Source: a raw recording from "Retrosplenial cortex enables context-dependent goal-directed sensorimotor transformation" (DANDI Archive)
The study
Thirsty head-fixed mice learn to lick for water within 1 s of a 3 ms whisker deflection, rewarded in only one of two background noises (alternating every 20 trials); licking after a tone is always rewarded. The authors ask how context changes cortical activity from sensation to movement.

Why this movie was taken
It is one of many task recordings, not chosen for what it shows. Awake female mouse RD042; GCaMP6f in layer 2/3 excitatory neurons (line inferred; file says GFP), brighter meaning more population calcium. Widefield through the skull, left dorsal cortex, no single cells; anterior right, lateral up, midline at the bottom. Pink noise, whisker not rewarded. Whisker deflections at 2.9, 9.3 and 25.4 s (first licks about 3.3, 9.6 and 25.7 s, no water); no-stimulus trial at 16.3 s, no lick response. Other movements are unlisted. One dF/F panel, -1.4% (black) to +3.9% (white), minus each pixel's 25th percentile; 15 raw frames averaged, so 0.15 s per frame, 0-29.85 s. Slightly smoothed; no haemodynamic, motion or bleaching correction by the clip's makers; blood volume also alters brightness. The top right corner is outside the brain.

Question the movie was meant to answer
Does cortical brightness change around whisker deflections, licks or the no-stimulus trial, where, and in what order?

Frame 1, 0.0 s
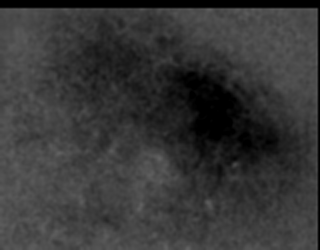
Excitatory neurons in layer 2/3 of the left dorsal cortex carry GCaMP6f, whose fluorescence rises when spiking lets calcium into the cells, so each patch reports the pooled activity of many neurons and their processes. From other work, a whisker deflection reaches the barrel field of primary somatosensory cortex by way of brainstem and thalamus, then secondary somatosensory and whisker motor cortex within tens of milliseconds, while licking engages anterolateral tongue and jaw areas. The recording can show whether those areas respond when pink noise means the whisker earns no water, although 0.15 s frames will blur the fastest steps.

Nearly three seconds before the first deflection, the anterolateral cortex is unusually quiet: a sharply dark territory, probably orofacial sensorimotor cortex, lies below its own lower-quartile baseline, and a weaker depression covers posterolateral cortex, probably including part of the barrel field. Medial and posterior areas sit near baseline, with one slightly brighter central patch that may be limb or trunk cortex. This pattern would suit a mouse holding its tongue and face still, but behaviour is not visible, and increased blood volume absorbing light could deepen the dark region. One frame cannot separate these.

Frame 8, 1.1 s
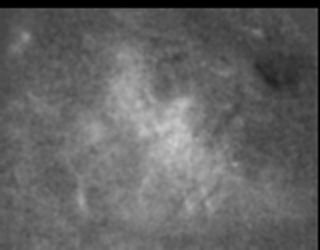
Dorsal cortex leaves its quiet state and becomes broadly active well before the first deflection at 2.9 s, so this activity is not evoked by the task whisker stimulus. The anterolateral depression fades markedly within 0.3 s, which makes slow blood volume a less likely main cause. By 0.6 s neurons in a compact lateral patch, probably somatosensory cortex between the barrel and tongue-jaw representations, brighten, then largely subside by 0.8 s.

A second, larger activation appears by 0.9 s as a band from lateral whisker somatosensory cortex toward anteromedial cortex. By 1.1 s its strongest part has shifted into central cortex, probably limb sensorimotor areas. Tongue-jaw cortex, low at the start, has joined it; only the far anterolateral edge darkens. In other mice, spontaneous whisking or body movement recruits such broad sensorimotor activity; that is my guess here, with a spontaneous cortical wave as the alternative. The abrupt rises favour calcium over blood flow, though the darkened edge and thin vessel-like edges suggest that brain motion contributes some contrast.

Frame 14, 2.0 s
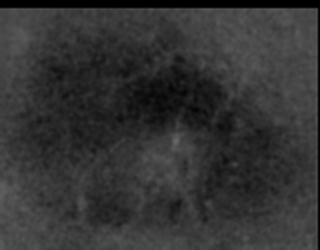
Dorsal cortex falls from broad activity into a widespread low state, still about a second before the whisker deflection. As central sensorimotor cortex dims, a posterior patch, probably visual or parietal association cortex, stands out at 1.2 to 1.4 s. Tongue-jaw somatosensory cortex then drops below baseline from 1.5 s, and by 1.7 s the depression also covers tongue-jaw and anterolateral motor cortex, with the barrel field following last. Posterior cortex holds out until 1.8 s, then darkens by 2.0 s, leaving a central, probably limb, patch near baseline.

The staggered fall suggests that firing declines area by area while calcium is cleared, perhaps as a movement ends or a cortical wave passes into a down phase. Delayed blood-volume increase could deepen it, but the previously brightest central patch stays least dark and posterior cortex drops within one frame, so blood alone fits poorly. Orofacial cortex is again among the lowest areas, as at 0.0 s, though whisker and posterior cortex have now joined the low state more fully.

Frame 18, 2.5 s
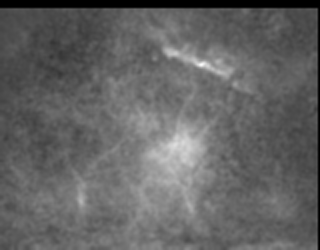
Dorsal cortex leaves its low state and the central, probably limb, sensorimotor area becomes active again, about 0.4 s before the whisker deflection, so this too is not stimulus-evoked. Tongue-jaw somatosensory cortex loses its depression between 2.0 and 2.2 s. A small patch near the barrel field brightens by 2.2 s, as does the central area itself. After little further gain at 2.4 s, central cortex jumps in one frame at 2.5 s to about 2.2% above baseline, with weaker brightening around it, including orofacial and whisker cortex, while posterior cortex recovers late.

Recruitment centred on the same area as at 1.1 s suggests another bout of limb or body movement, though a spontaneous wave remains possible. A sharp streak along the anterolateral edge and thin branching lines strengthen with the jump; these are probably vessel edges displaced by brain motion, which fits movement but may also inflate the brightness. The diffuse central patch is harder to explain by edge motion alone. The cortex will therefore meet the deflection from an already changing baseline.

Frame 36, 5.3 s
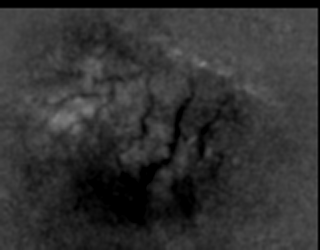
Excitatory neurons extend the pre-stimulus activation, then a delayed blood-volume response takes over the signal. Central, probably limb, cortex and a posterior patch, probably visual cortex behind the barrel field, are already rising at 2.7 s, before the deflection. By 3.0 s whisker somatosensory cortex gains about 0.5%, perhaps a whisker response, but surrounding posterior cortex gains as much. At about 3.2 s, as licking begins, medial and anterior cortex jump within one frame while the anterolateral edge darkens and vessel streaks appear. Mice with calcium-insensitive GFP show the same jump when they lick, so brain motion probably supplies much of it. Central activity is brightest from about 3.2 to 3.5 s, at the limit of the brightness scale.

From 3.6 s it falls, while branching vessels emerge dark by 4.1 s and widen through 5.3 s, with a deep posteromedial depression around them. The lag and tree shape suggest that dilated pial vessels absorb light, so this is not simply neuronal silence; similar darkness follows licking in the GFP mice. The posterior patch outlasts the central one.

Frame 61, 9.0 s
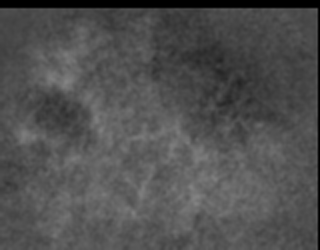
Blood volume recovers and neuronal signals become readable again before the 9.3 s deflection. The posterior patch, probably visual cortex, has largely lost its signal by 5.8 s while the posteromedial depression is still deep. The dark vessels then shrink to a Y-shaped trunk by 6.5 s and nearly vanish by 7.2 s, as expected if dilated pial vessels return to resting calibre over seconds. By 9.0 s that trunk is slightly brighter than the surrounding tissue, perhaps a mild undershoot in blood volume.

Whisker, tongue-jaw and central cortex brighten abruptly at 6.3 s, and a central band and a focus near auditory cortex at 7.7 to 7.8 s, each time with the sharp anterolateral streak I linked to motion. No trial falls here, so these are probably movement bouts. Activity shifts toward anterior, probably tongue-jaw and anterolateral motor, cortex by 8.4 s, then weakens. By 9.0 s probable visual cortex and orofacial cortex are both below their surroundings, while the barrel field is slightly active, so the next deflection meets a lower baseline than the first.

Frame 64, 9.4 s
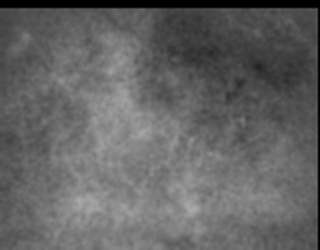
Dorsal cortex switches from a low baseline to broader activity as the whisker moves, before the first lick near 9.6 s. Activity strengthens slightly by 9.3 s, in the frame that probably includes the deflection, then jumps at 9.4 s along a band from secondary whisker cortex through the barrel field into central cortex. The barrel field rises by about 0.8%, more than the cortex around it. Posteromedial cortex and a small anteromedial focus, possibly whisker motor cortex, rise in the same frame, so the order of areas is unresolved. The depressed patch behind the barrel field, probably visual cortex, deepens at 9.2 s, then largely fills in.

The timing and place suit a whisker-evoked response; in other work a deflection first lights primary and secondary whisker somatosensory cortex (PMC8285666). The wide extent suggests movement or arousal contributes. Tongue-jaw cortex gains little, so licking-related activation is not evident there. The abrupt rise favours calcium over the slower blood-volume response.

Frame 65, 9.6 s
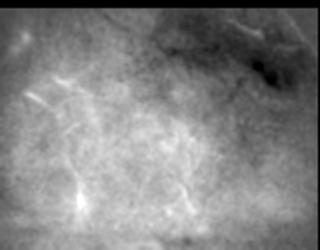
Excitatory neurons in central cortex probably become much more active as licking begins, so the response grows beyond the lateral band seen at 9.4 s. The strongest diffuse gain is in central, probably limb and trunk, sensorimotor cortex and the posteromedial cortex behind it, while the barrel field brightens less. That shift suits an early whisker response giving way to movement-related activity, though one frame containing the first lick cannot separate lick preparation, licking and general arousal.

The brain has probably also moved: sharp bright streaks appear along posterior and medial vessels within 0.15 s, and hard-edged dark spots deepen along the far anterolateral edge. Mice with calcium-insensitive GFP show the same medial jump, bright vessels and usually the dark edge when they lick, so the posteromedial gain of about 1.3% need not be neuronal at all. Tongue-jaw somatosensory cortex, medial to the dark spots, rises by about 0.7%, but GFP signals there rise as much, so this frame alone does not show lick-related firing.

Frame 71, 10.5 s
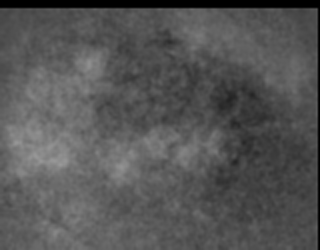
Dorsal cortex narrows its broad response to a few areas, then the main one shuts down. As the vessel streaks and dark anterolateral spots fade between 9.8 and 10.1 s, much of the posteromedial brightness goes with them, so brain motion or a focus shift probably inflated it. Central, probably limb, cortex stays strongly active as a compact patch through 10.2 s, which supports real calcium signals there and perhaps continuing body movement after the first lick. It stretches posteriorly at 10.4 s and breaks into weak foci by 10.5 s, as expected when firing falls and calcium is cleared.

A posterior, probably visual, area and a small posterolateral focus fade more slowly. A small spot beside tongue-jaw somatosensory cortex rises above its neighbours at 9.8 s, just after the first lick, a weak candidate for lick-related firing. Tongue-jaw cortex stays about 1% above baseline until 10.2 s, then darkens from 10.4 s, perhaps through reduced firing or early blood-volume increase, although no broad dark vessel tree has appeared yet.

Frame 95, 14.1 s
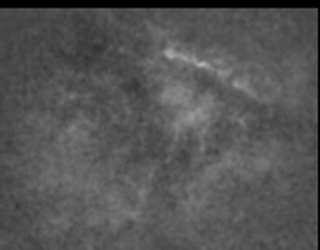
A deep, short-lived depression follows the response, then orofacial sensorimotor areas reactivate with no trial. Dark branching vessels appear by 10.8 s, and by 11.1 s darkness spans whisker, tongue-jaw and central, probably limb, cortex, while the far anterolateral and posterior edges are spared. The lag and the vessel tree fit increased blood volume absorbing light. The fast onset does not require reduced firing, because GFP that cannot report calcium falls by about 2% within 0.6 s after licking in other mice; reduced firing may still add. Recovery is nearly complete by 12.3 s.

Tongue-jaw somatosensory and anterior, probably tongue-jaw and anterolateral motor, cortex then brighten together, by about 1.5% at 12.5 to 12.9 s, while the central area is still dim. This pairing suits jaw, tongue or other facial movement, though a cortical wave is possible. Tongue-jaw motor cortex fades by 13.5 s, and a patch beside tongue-jaw somatosensory cortex persists at 14.1 s. The sharp anterolateral streak returns then, probably from brain motion. A faintly bright forked trunk resembles the vessel undershoot proposed at 9.0 s.

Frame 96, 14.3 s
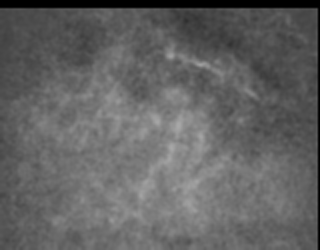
Whisker, central and posteromedial cortex become active together within one frame, about two seconds before the no-stimulus trial, so no listed event explains the change. The barrel field and central area gain most, about 1% each, along a band between them, with smaller gains in posteromedial and anteromedial, probably motor, cortex. Tongue-jaw somatosensory cortex stops standing out as its surroundings catch up and it holds nearly steady. Only the far anterolateral edge drops at the same moment.

These unequal changes argue against a field-wide brightness shift. The speed favours calcium over blood volume, so local firing probably spreads into a broad state change, through movement, arousal or a spontaneous wave; self-generated whisking would suit the barrel gain. The edge darkening resembles that during licking at 9.6 s, though weaker, and probably reflects brain motion rather than reduced firing. The forked trunk brightens along with the tissue and stays slightly brighter than it, which fits narrowed vessels beneath a rising neuronal signal rather than a new vascular event.

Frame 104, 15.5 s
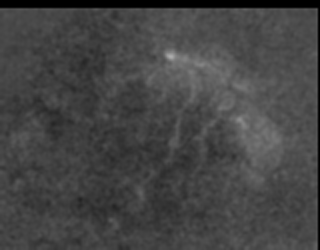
Dorsal cortex drops out of its broad active state area by area, then anterior and lateral orofacial areas activate as the rest stays quiet, still before the no-stimulus trial at 16.3 s. Anterior motor and much of medial cortex dim by 14.4 s, leaving a posterior, probably visual, area and a central-to-medial patch. The medial patch fades first and the posterior area nearly vanishes by 15.0 s. Dilated vessels are not needed to explain this: the forked trunk stays brighter than the dimming tissue, whereas dilated vessels would probably darken, so falling firing and calcium clearance fit better.

A lateral patch beside tongue-jaw somatosensory cortex stays depressed from 14.4 to 14.8 s, then joins a curved band rising by 15.3 s toward an anterior focus, probably tongue-jaw and anterolateral motor cortex. The band broadens laterally by 15.5 s. As at 12.9 s, this pairing suits jaw, tongue or other facial movement, with a cortical wave as the alternative. The sharp lateral streak may partly reflect brain motion, but the diffuse anterior focus less so.

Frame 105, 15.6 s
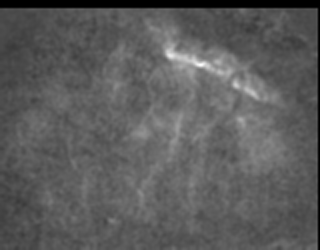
Posteromedial, whisker and central cortex leave the low state within one frame, while the mouse's brain probably shifts, about 0.7 s before the no-stimulus trial. Tissue that was darkest at 15.5 s rises by about 0.7 to 1.1%, most in central cortex, and a small patch appears beside central, probably limb, cortex, although it sits where thin vessel-like lines meet. Orofacial cortex and the anterior, probably motor, focus gain about 0.5%, so the focus stands out less.

The sharpest change is the anterolateral streak, which lengthens into a bright, beaded line. Neuronal calcium would spread diffusely, so a displaced vessel boundary fits better. Unlike at 9.6 s, the far anterolateral edge does not darken, so the brain may have moved differently from during licking.

A movement bout, perhaps whisking or facial movement that has grown to involve the body, could explain both the brain shift and the spread of activity, but a focus change might add to the even rise.

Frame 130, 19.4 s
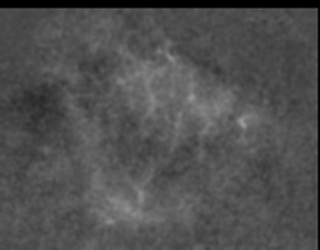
Dorsal cortex passes through the no-stimulus trial without the barrel-field step or sustained broad response seen around the 9.3 s whisker deflection. Tongue-jaw and central-to-anterior cortex is already active at 16.2 s, before the trial, but by 16.8 s activity has weakened to a lateral somatosensory patch and a faint anterior, probably motor, area. The anterolateral streak has shrunk to a stub, as expected if the brain moved back.

Tongue-jaw somatosensory cortex then brightens to about 2.2% by 17.4 s, with tongue-jaw motor cortex but little barrel-field change, and the streak flares at 17.6 s: probably a jaw or facial movement, since no lick response is listed. By 18.1 s the lateral part has faded, leaving two compact foci near tongue-jaw motor cortex; the sharper one probably includes a vessel edge. Posterior cortex darkens by 18.8 s. The forked trunk stays bright, so reduced firing fits better than another large vessel dilation, although capillary blood volume could contribute.

At 19.4 s tongue-jaw cortex recovers and posteromedial, possibly retrosplenial, cortex brightens while probable visual cortex stays low, suggesting another spontaneous state change.

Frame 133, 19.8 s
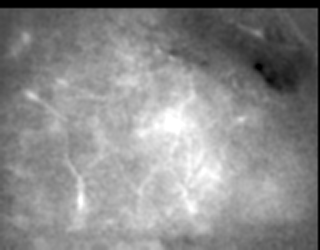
Neurons in lateral and central sensorimotor cortex fire up without any listed trial, and activity then spreads across most of dorsal cortex. By 19.5 s a lateral patch just in front of the whisker areas, perhaps face cortex, and a compact central patch between limb and tongue-jaw areas rise with a band toward anterior motor cortex, while the posteromedial patch holds. The barrel field gains about 1% too. The two main foci intensify by 19.6 s as anteromedial, probably motor, cortex strengthens. By 19.8 s the lateral focus has dimmed, but central cortex peaks, tongue-jaw cortex reaches 2.8%, and posterior and medial areas brighten.

Self-generated facial or whisker movement growing into body movement would suit this order, with a cortical wave less likely because the brain probably shifts too: sharp posterior and medial vessel streaks and dark anterolateral spots return, as at 9.6 s. That shift may inflate the final broad rise, though the earlier diffuse foci precede it. The last frame closely resembles 9.6 s, but the first does not resemble 9.4 s, where the barrel field and its surroundings led.

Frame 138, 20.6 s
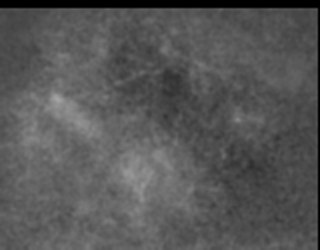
The broad, unprompted activation shuts down within about 0.8 s, from sensorimotor cortex backward. The lateral focus falls first. The compact central focus, still near 2.9% at 20.0 s, halves by about 20.3 s, while a diffuse glow persists medial to it. By 20.4 s this glow has contracted toward posteromedial cortex, and an oblique posterior band, probably visual or parietal, stands out; both weaken by 20.6 s but outlast the rest. Tongue-jaw and barrel somatosensory cortex and anterior, probably motor, cortex fall lowest.

Falling firing plus calcium clearance fits this speed and staggered order. Thin vessels appear slightly bright against the darkening lateral tissue, which argues against dilated surface vessels, although capillary blood volume may contribute.

The posterior streaks and dark anterolateral spots fade alongside, and the far anterolateral edge brightens back, as expected if the brain moves back after a movement bout. The offset resembles 10.1 to 10.5 s, so that posterior-lagging shutdown needs neither whisker stimulus nor a listed lick.

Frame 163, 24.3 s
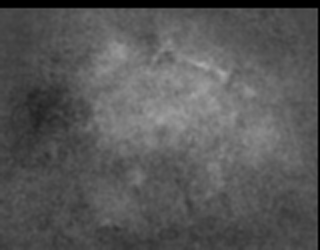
Dorsal cortex swings between depression and activation with no listed trial. By 21.1 s, a deep trough covers the orofacial, whisker and central territory active at 19.5 to 19.8 s, so such a rebound needs neither whisker nor lick. It is smoother than at 11.1 s and lacks a dark vessel tree, which leaves more room for suppressed firing, although blood in small vessels could also darken tissue evenly.

At 21.6 s medial brightening, vessel streaks and a dark anterolateral edge mark another brain shift, much as during licking. Central, probably limb, cortex then fires strongly from 21.8 to 22.2 s, suggesting a movement bout. By 22.5 s, activity is centred more posteromedially, and a compact lateral focus, probably secondary whisker or auditory cortex, lights up. That focus outlasts the central activity at 23.1 s, when a neighbouring posterior patch joins it.

By 23.7 s, the central-posteromedial area has turned dark, with dark probable vessels at 23.5 s. This roughly one-second reversal fits local vasodilation after calcium falls. By 24.3 s, that area has largely recovered and lateral to central cortex is broadly active, while probable visual cortex stays low. The 25.4 s deflection may therefore meet an already active sensorimotor cortex.

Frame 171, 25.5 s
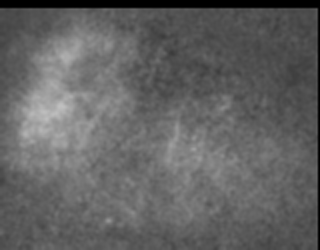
Activity passes from sensorimotor to posterior cortex just before the whisker moves, and the barrel field then responds. Lateral-to-central cortex extends its activity anteriorly by 24.4 s, then declines from its posterior side, and a compact posterolateral focus, probably auditory cortex, is bright by 24.8 s. Probable visual cortex stays low until 24.9 s and is clearly active by 25.4 s, so its rise begins before the deflection. A spontaneous front-to-back wave or arousal change could explain this order. Most sensorimotor activity had faded by 25.4 s.

At 25.5 s, in the first frame after the deflection, the barrel field jumps from about 0.5 to 1.3%, a compact step well above its surroundings, with a smaller rise in secondary whisker cortex. Visual cortex also gains, its strongest yet in this interval. The brain shows no vessel streaks or edge darkening, and the lick has not begun, so this is the clearest candidate whisker response so far. Similar barrel steps arose without a deflection, as at 14.3 and 19.5 s, so the timing carries the argument.

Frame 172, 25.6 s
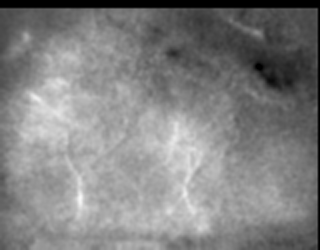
Dorsal cortex switches into a broadly active state as licking begins, about 0.2 s after the whisker moved and one frame after the barrel field responded. Posteromedial, central and anteromedial, probably motor, cortex all rise by about 1.2 to 1.5% within one frame. The barrel field adds about 0.6%, and already-active visual cortex about 0.9%. This order, whisker cortex first and then the rest, repeats 9.4 to 9.6 s, although the second step may be movement rather than spread of whisker input.

The brain probably shifts with the movement: sharp bright lines trace posterior and medial vessels, and hard-edged dark spots reappear along the far anterolateral edge. The same signature came with licking at about 3.2 and 9.6 s and with no listed event at 19.8 s, so it is not specific to whisker trials. Calcium-insensitive GFP also jumps medially when other mice lick, so the even medial rise may owe little to calcium. Tongue-jaw cortex, medial to the dark spots, rises by about 0.7%, no more than GFP does there.

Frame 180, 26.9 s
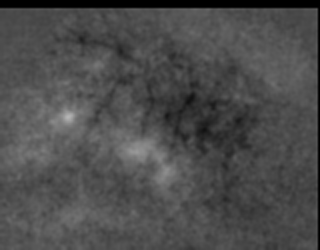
Neurons in tongue-jaw and central, probably limb, cortex carry the response past lick onset before it shuts down and a probable vascular response begins. A compact spot beside tongue-jaw somatosensory cortex jumps by about 1% at 26.0 s, roughly 0.3 s after the first lick, while posterior and medial cortex fade. Its focal shape is unlike the smooth signal of GFP mice, so this is the best candidate lick-related firing in this trial; it fades by 26.2 s. By 26.1 s the signs of brain shift have gone, along with much of the medial brightness, so motion or focus probably inflated the even rise at 25.6 s. The central patch becomes compact and brighter, which supports real calcium there, perhaps from continuing body movement.

Firing probably falls from 26.3 s: by 26.7 s only weak central foci remain, with a compact posterior, probably visual, focus still distinct at 26.9 s. Orofacial and barrel cortex darkens, and thin branching vessels stand out dark by 26.9 s, about 1.2 s after licking began. This fits early vasodilation, perhaps with reduced firing. Residual central calcium may mask absorption there.

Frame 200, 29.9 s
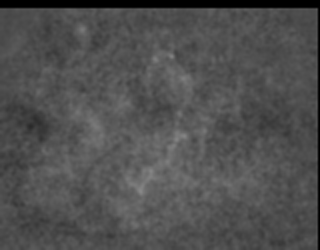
Sensorimotor cortex completes the depression that began at 26.9 s, then recovers from its edges inward. By 27.3 s, about 1.6 s after licking began, darkness spans lateral and central cortex and is deepest along widened branching vessels, so blood absorption is probably a main cause, with reduced firing possible. The central patch has vanished too, as expected once its residual calcium no longer masks absorption.

A compact focus near auditory cortex brightens from 27.5 s while its surroundings are still dark. By 27.9 s only a central band stays low. The auditory focus peaks at 28.2 s with probable visual cortex, anterior cortex follows at 28.4 s, and these give way to diffuse anteromedial and posteromedial activity by 28.8 s: probably another spontaneous state change, as no trial falls here. Posterior cortex dims by 29.4 s, and most areas are near baseline by 29.9 s. Thin bright lines roughly follow formerly dark vessels, fitting a constriction undershoot.

Across the movie, broad activation recurs with licks but also without listed events. A barrel-field rise in the first frame after the deflection, before the lick-time jump, is clear at 9.4 and 25.5 s and weaker at 3.0 s.

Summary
Layer 2/3 excitatory neurons brighten GCaMP6f when firing raises their calcium; blood volume and brain motion also shape this uncorrected signal. Dorsal cortex starts with orofacial cortex unusually low (0.0 s), then alternates between active and quiet states. Central, probably limb, cortex activates before the first deflection (2.5 s), is brightest at about 3.2 to 3.5 s, and gives way to a dark vessel tree by 5.3 s, probably dilated vessels absorbing light. After a quieter baseline at 9.0 s, whisker somatosensory cortex and a band into central cortex rise at 9.4 s, and broad activity accompanies licking at 9.6 s. The no-stimulus trial passes without a comparable barrel step or sustained activation. Yet tongue-jaw cortex activates at 17.4 s and broad activity arises at 14.3 and 19.5 to 19.8 s, with no listed event. At 25.5 s the barrel field jumps just after the deflection, and licking at 25.6 s brings another broad rise, followed by vessel-like darkening at 26.9 to 27.3 s and near-recovery by 29.9 s. Self-generated movement or arousal probably drives much of the rest.

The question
Largely yes for whisker deflections, partly for licks. The barrel field rises in the first frame after each deflection, before the jump at licking: by about 0.8% at 9.4 and 25.5 s, standing out from its surroundings, and by 0.5% at 3.0 s, on an already rising background. The maps of these three steps are among the four most like this mouse's response to a rewarded deflection in another recording, out of 199 frame-to-frame steps. Similar barrel steps occur unprompted (6.3, 14.3, 19.5 s), so three trials suggest rather than prove it. Around licks (3.2, 9.6 and 25.6 s), central, medial and anterior cortex jump together, but mice with calcium-insensitive GFP show the same medial jump, so much of it is probably brain motion. The compact central patch at 10.2 and 26.1 s, and a spot beside tongue-jaw cortex at 26.0 s, weaker at 9.8 s, are better candidates for calcium. The no-stimulus trial (16.2 to 16.8 s) shows waning activity. Whisker cortex leads the broad rise, but 0.15 s frames and motion leave the order among motor areas open. One context cannot show a context effect.

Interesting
1. Posterior, probably visual, cortex follows its own timing. It is dark while its surroundings are near baseline at 9.0 s, but outlasts sensorimotor activity at 10.5, 20.6 and 26.9 s. Arousal or a travelling wave could cause this. I am moderately sure of the pattern, less of the area; retinotopic mapping with pupil and face video would test it.

2. Deep depressions follow active periods but differ: vessel-shaped after all three lick bouts (by 5.3, 10.8 and 26.9 s), smooth and without a dark tree at 21.1 s. GFP mice also darken a second or two after licking, so blood can explain much; the smooth one may include reduced firing. 405 nm or reflectance imaging with electrophysiology would separate them.

3. A forked trunk is slightly bright at 9.0, 14.3 and 29.9 s, along the course of vessels that had been dark. Vessels may constrict beyond rest after dilating, although the percentile baseline could create this. Confidence is low; two-photon diameter measurements would decide.

